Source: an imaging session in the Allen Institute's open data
# A band of visual cortex that answers a picture after it has gone

Partway down one column of this mouse's primary visual cortex, the neurons change character within about 40 µm. At a depth of 201 µm they behave like a relay: they respond first, and they pass on a repeated picture about 70% as strongly as a new one. Just beneath, at 239–280 µm, almost a third of the neurons do something else. They become active in the blank interval after a preferred picture, their calcium signal peaking nearly half a second after it has disappeared. Near the surface, meanwhile, neurons respond weakly to repeats and several times more strongly when the picture changes.

The column therefore carries two records of the recent past: reduced responses near the surface and ongoing activity at depth. Both the responses and the ongoing activity are strongly disturbed by something the mouse does every few seconds, which is to stop running and lick.

## The circuit and the experiment

In the textbook circuit, the thalamus drives layer 4, layer 4 drives layers 2 and 3 above it, and layer 5 below sends the result to other parts of the brain. Here 3,844 neurons were followed together in eight planes, 400 µm wide and 47 to 316 µm deep, each imaged 9.5 times a second. The calcium indicator, jGCaMP8s tethered to ribosomes in the cell body, was expressed without regard to neuron class, so excitatory and inhibitory cells are mixed. Activity is given as percentage change in fluorescence (ΔF/F).

The mouse, a female of almost seven months, was at a late training stage of a change-detection task. One of eight natural images flashed for 250 ms and repeated after 500 ms of grey. Licking when the image changed earned water. "New image" below means only that it differed from the previous one. Over the hour there were 253 changes, and 170 flashes were omitted. She caught 88% of the scored changes, typically licking at 415 ms, and licked on 23% of sham changes. She also ran almost constantly, at a median of 49 cm/s, and halted to lick.

Two of the pictures also belong to another of the institute's image sets, so she may have known them better than the other six. Her earlier exposure is not recorded here.

All measurements come from this one session. Layer names and mechanisms are interpretations.

## 1. Cells at 200 µm respond first, just above a sharp border

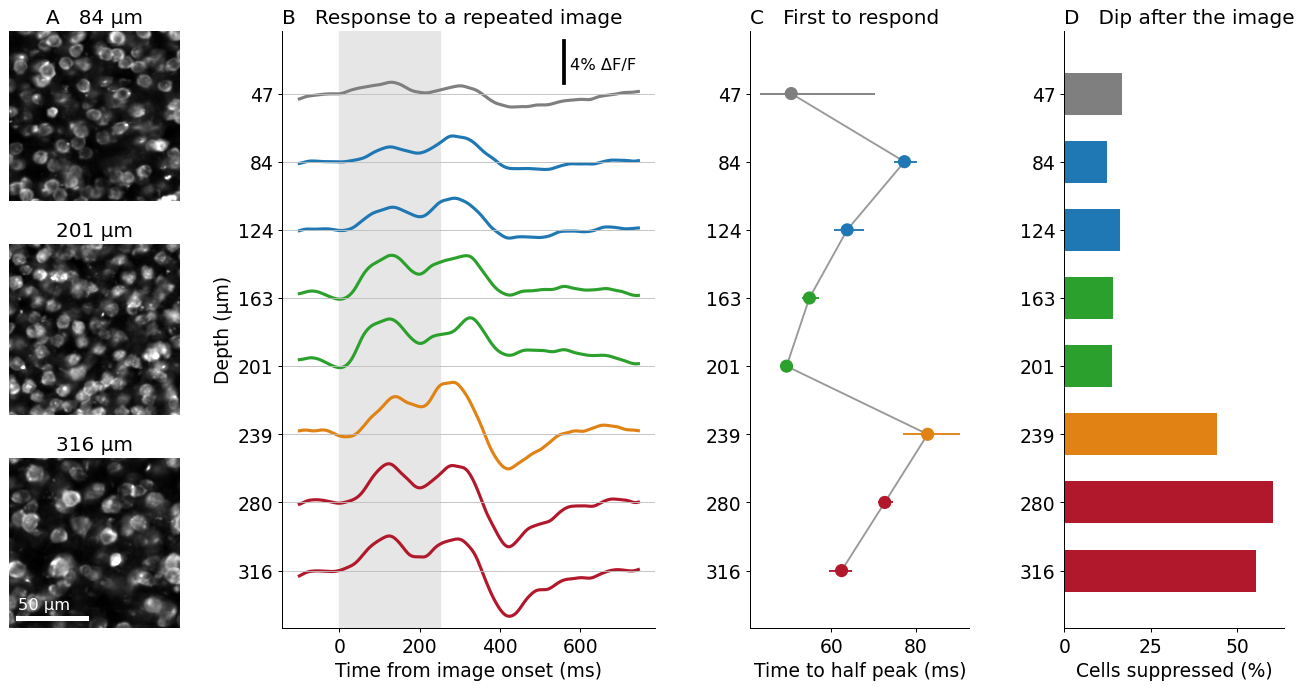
*Average responses to 2,103 repeated flashes without licking. Shading marks the image; error bars are 95% intervals.*

Neurons at 201 µm reached half their first peak 49 ms after image onset. The response came progressively later up the column, at 55 ms at 163 µm, 64 ms at 124 µm and 77 ms at 84 µm. Deeper cells also lagged, at 62–83 ms. The sparse top plane appeared early, but its response was small and its timing uncertain. Strongly driven single cells confirmed the lead of the middle planes, with medians of 57 ms at 201 µm, 62 ms at 163 µm and at least 71 ms everywhere else.

The planes differed even more once the image ended. About 170 ms after it vanished, 58% of neurons at 280–316 µm fell reliably below their pre-flash level, as did 44% at 239 µm. At 201 µm and above, only 14% did. The deep dip followed all eight images and occurred whether the mouse was speeding up or slowing down. At 280–316 µm it was absent when the flash was omitted. At 239 µm activity fell just as far without a flash, so there it may reflect earlier activity dying away. The cells that had been most active between flashes dipped furthest. In the two deepest planes this suggests a brief wave of inhibition, or withdrawal of excitation, acting on cells that otherwise fire steadily.

Cell bodies were 10–10.6 µm across from 84 to 239 µm, marginally smallest and most numerous at 201–239 µm, and grew to about 12.4 µm at 316 µm. Timing and size together suggest that the input layer lies near 200 µm and that the deepest planes reach layer 5. That is much shallower than usual, so the cortex may be compressed under the window or the depth reference offset. No layer marker was available to settle this.

## 2. Gap cells report which picture has just disappeared

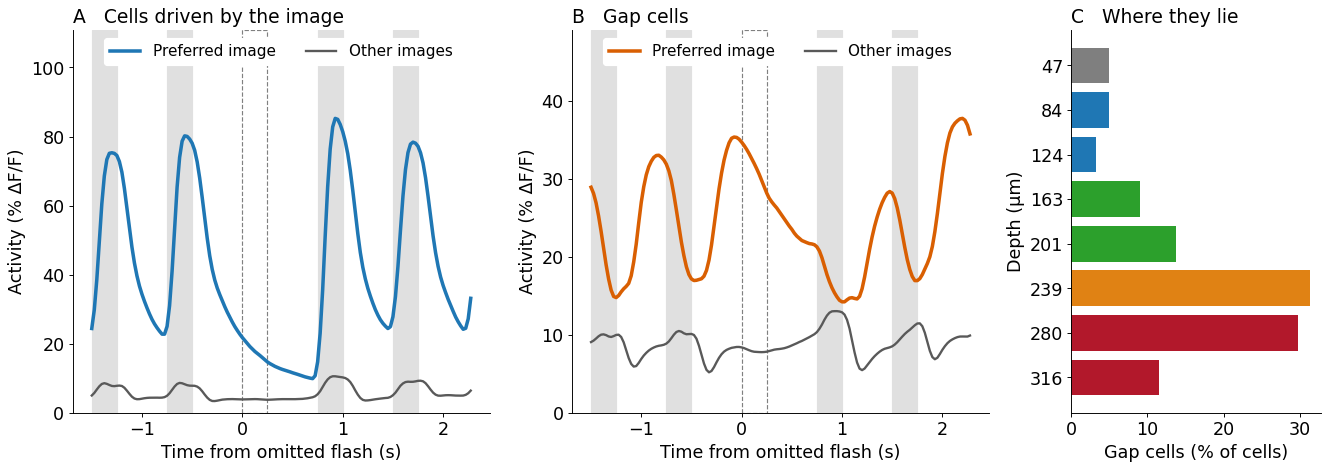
*Activity around an omitted flash (dashed outline), from trials not used to choose the cells. Grey bars are images. Gap cells peak a little lower here than on the lick-free repeats quoted below.*

Across the column, 552 neurons (14%) were clearly selective for one image late in the grey interval and were more active then than during the image itself. I call them gap cells. They made up 31% of neurons at 239–280 µm, 14% at 201 µm, 12% at 316 µm and 4% in the top three planes. Allowing for differences in noise between planes narrowed this contrast but left it at roughly fivefold between the band and the surface.

On independent trials, gap cells reached 41% ΔF/F after their preferred image and 10% after the others, and 86% kept the same favourite. All eight images had their own gap cells. The median cell's fluorescence peaked 450 ms after the image ended, just before the next flash was due; the firing inferred from it peaked earlier, at about 300 ms. This cannot be the fading tail of the indicator, because in 83% of these cells the signal rose reliably while the screen was blank. Subtracting all of the surrounding background fluorescence left their distribution much the same.

Gap cells were not replaying their response to the picture. Their preferences in the gap were almost unrelated to their preferences when an image first appeared (correlation −0.04). If anything they leaned the other way: 76% responded less to the onset of their gap-preferred image than to other images, against about 60% expected by chance. The signal may also accumulate. On the 11 changes that the mouse ran through, ten of them to the same picture, it began at 55% of its usual strength and reached full strength around the fourth flash, although leftover calcium would add to such a climb.

My guess is that this is a rebound, a neural negative afterimage: a picture holds a cell or its inputs down, and the cell fires when released. It could begin in the retina or thalamus. Delayed, orientation-selective reactivation is known in mouse visual cortex (PLoS Biology, 2015, PMC4537103), although it followed much briefer flashes and may be a different phenomenon. What this session adds is the concentration of late activity in a narrow band.

Nothing here shows that the mouse uses it. The strength of the gap signal predicted neither hits versus misses (p = 0.6) nor, at comparable running speeds, false alarms (p = 0.8).

## 3. An omission lets the gap run on

When a flash was left out, the column produced no burst at the expected time. Gap cells passed their usual peak and faded, retaining 46% of their image-specific fluorescence a little over a second after the last picture, although their inferred firing had nearly ceased. The next gap was still weakened, at 70% of normal when the mouse did not lick, and the one after had recovered.

Near the end of the lengthened blank, the population still identified the previous image on 88% of omissions, against 12% for shuffled labels. That figure may owe much to lingering calcium, since ordinary image-driven cells alone gave 79%. Electrical recordings in this task found little information about the omitted image (Science Advances, 2025, PMC12094227).

A small group of 114 neurons (3%), commonest at 316 µm, climbed during omissions beyond anything they reached in a normal cycle. Their average rise began about 300 ms before the missing flash was due and continued smoothly through it. They look like cells recovering from the last flash with nothing to knock them down again. The same electrical study described such uninterrupted ramps.

The mouse, however, did follow the rhythm. She slowed by about 5 cm/s just before each flash and regained 5 cm/s after seeing a repeat. If nothing appeared, she lost a further 6 cm/s. She seems to have prepared to stop on every cycle and treated the repeated picture as permission to go on.

## 4. Repeats lose strength towards the surface

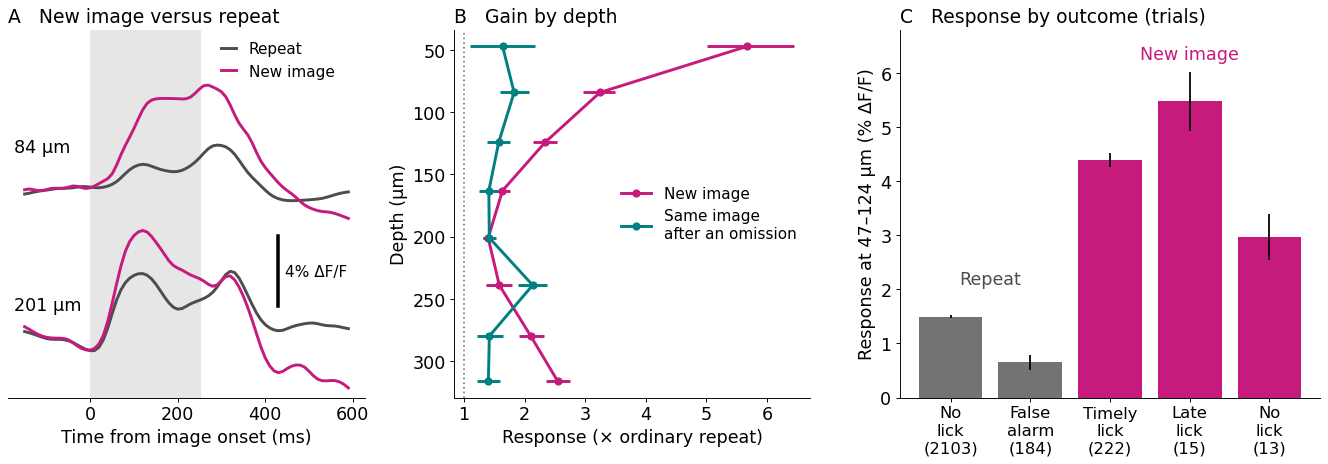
*Responses are rises above the level just before the flash. Error bars are 95% intervals in B and standard errors in C. The last bar in C is low because most of those changes were to one weak picture.*

A new image evoked a similar average response at every depth, 3.6–5.7% ΔF/F. What varied was the response to a repeat, which shrank from 3.2% at 201 µm to 0.6% at 47 µm. A new image was therefore 1.4 times as effective as a repeat at 201 µm, 2.3 times at 124 µm, 3.2 times at 84 µm and 5.7 times at 47 µm. That last ratio is rough, because the repeat response there was no larger than the stray screen light subtracted from it. The advantage also grew downward, reaching 2.5 at 316 µm.

This profile survived adjustment for image identity, running speed and time since the last lick. It was gentler for single cells viewing their preferred image, at 1.5 at 201 µm and 2.8 at the top. It was gentler still for total activity, as opposed to the rise at each flash, at 1.3 and 1.8. Few cells were general change detectors: only 86 (2%) were enhanced for at least six of the eight images.

A pause acted differently from a change. After an omission, the returning image evoked 1.4 times the usual response at 201 µm, as much as a new image did. In the top two planes it evoked less than twice the usual response, far short of a new image. At 239 µm the pause was more effective than a change, 2.1 against 1.6. Part of the gain after a pause reflects activity having more time to settle before the flash.

A plausible reading is that the input layer adapts mildly and recovers in about a second, while later synapses add a stronger, longer-lasting loss specific to the repeated image. A model built on depressing synapses has reproduced layer 2/3 responses and mouse errors in this task (PLoS Computational Biology, 2021, PMC8480767). Image-specific inhibition could produce the same profile.

## 5. The change signal explains few of the mouse's mistakes

Activity in the first 250 ms separated changes from repeats well, even for an image the readout had not been trained on. It scored 0.94 on a scale where 0.5 is chance and 1 is perfect. The same readout could not tell 184 false alarms from repeats that the mouse correctly ignored (0.49). Other readouts could, largely by picking up her slowing; with running matched, false alarms carried about a fifth of a real change's signal or less. When she licked in error, these neurons had reported something close to a repeat. Such licks depended on waiting: she licked on 2% of repeats 1.5–3 s after her previous lick, and on 20% after 4.5–6 s.

Of 28 misses, 15 were merely late licks, and upper-plane responses on those trials were at least as large as on hits. Eleven of the other 13 involved a single picture. That picture drove the upper planes least, 2.4% ΔF/F against 3.2–5.9% for the rest, and she caught it 66% of the time against 92% for the others. Yet on these few trials its response was no smaller when she missed it (2.8%) than when she caught it (2.4%). Nor did stronger change signals bring faster licks.

This hard picture and the next hardest, caught 80% of the time, are the two she may have known best. Familiar images evoke smaller responses in this task (eLife, 2020, PMC7043888), so one guess is that she was partly licking to novelty.

One kind of error may have a sensory origin. She licked on only 2% of omissions but on 41% of the flashes that followed them, compared with 9% of ordinary repeats, a pattern also reported in the 2021 study. The picture mattered greatly: she licked after 55% of omissions with the six easier pictures and 6% with the two hard ones, which drove the upper planes about half as strongly. Flashes after an omission looked partly like changes to the readout (0.76), as recovery from adaptation would predict. But that was true of both groups of pictures, and among the easier six it barely distinguished the flashes she licked at.

## 6. Just before a lick, the deep cells fall quiet

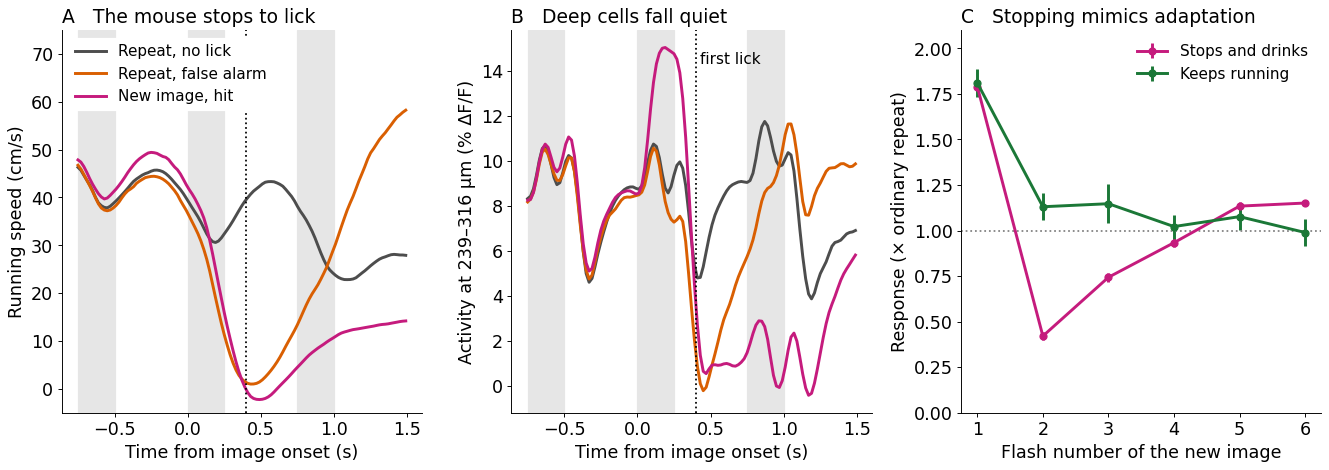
*In A and B, no-lick repeats are matched to false alarms for image, prior speed and waiting time. C shows image-driven cells viewing their preferred image, with standard errors.*

False alarms reveal the effect of acting, with no change of picture and no reward. Until about 200 ms after image onset, average activity on these trials matched that on comparable no-lick trials. Then it collapsed. At 239–316 µm, activity 350–670 ms after onset was 1.8% ΔF/F instead of 7.0%. Among those cells, 54% were reliably reduced and 2% increased. In the planes above, 34% were reduced and 5% increased. Equally active cells fell about equally at every depth, so the deep planes lost most largely because they held more active cells.

The fall began 100–200 ms before the tongue reached the spout, but after braking had started. It therefore looks like a consequence of stopping, or of the command to stop, rather than a cause of the decision. In 22 spontaneous halts in front of a grey screen, with no licking, cells at 239–280 µm also dropped, by 1.8 percentage points (p = 0.003), while those at 84–201 µm did not reliably change.

Movement of the brain is an unlikely explanation. A shift in focus should alter quiet cells as well as active ones, yet on false alarms the quietest lost 0.2 percentage points and the most active about 10. Running is known to raise visual responses in this area (eLife, 2016, PMC5030095). Here the steady activity of the band that holds the gap cells seems to depend on that drive, falling within a few hundred milliseconds of a halt. The pathway responsible is unknown.

## 7. Stopping to drink masquerades as adaptation

The obvious way to measure adaptation is to compare the first and second flashes of a new image. After a hit, image-driven cells went from 1.8 times their usual repeat response to 0.4 times, and then recovered over the next three flashes. Simple fatigue would not reverse while the same picture kept coming.

The changes that the mouse ran through point to the explanation. The first response was identical, at 1.8, but the second was 1.1 and later ones stayed close to 1. Only 11 such trials occurred, ten of them with the hardest picture, but the contrast held within that picture: 0.3 after stopping and 1.2 when she kept running.

For that picture at least, adaptation proper was nearly complete after one flash and removed about 40% of the response. Roughly half of the apparent first-to-second drop came with stopping and drinking, which these trials cannot separate. The gap signal was affected too. It was absent in the first interval after a hit and roughly halved by a false alarm, so it would make a fragile memory.

## 8. Over the hour, responses to some repeated pictures fade

From the first quarter hour to the last, the average response to repeats fell by 26% (95% interval 15–32%). The decline appeared at every depth and survived adjustment for running speed, although it was uneven, with a temporary recovery near the 50th minute. About a third of it came from slightly higher activity between flashes. Pictures differed widely: three lost 45–79% of their response, while three others, including the two hard ones, lost about a tenth or nothing.

Responses to changes probably faded too, though less. They ended only 4% lower, but were down 18% in the third quarter hour, and about 12% at the end once running and trial timing were allowed for.

Focus drifted by no more than 1.5 µm, overall brightness fell by only 2–7%, and the mouse kept working, catching 83% of changes at the start and 91% at the end. The identity code was stable: a readout built on the first quarter hour named every tested repeat in the last. The gap signal did not fade either.

Slow habituation, perhaps as less familiar pictures lost their novelty, would explain why some faded and others did not. A gradual change in arousal could contribute, and no pupil measurement was available to test it. Either way, the column ended the hour with the same code for each picture and a weaker answer to several of them.

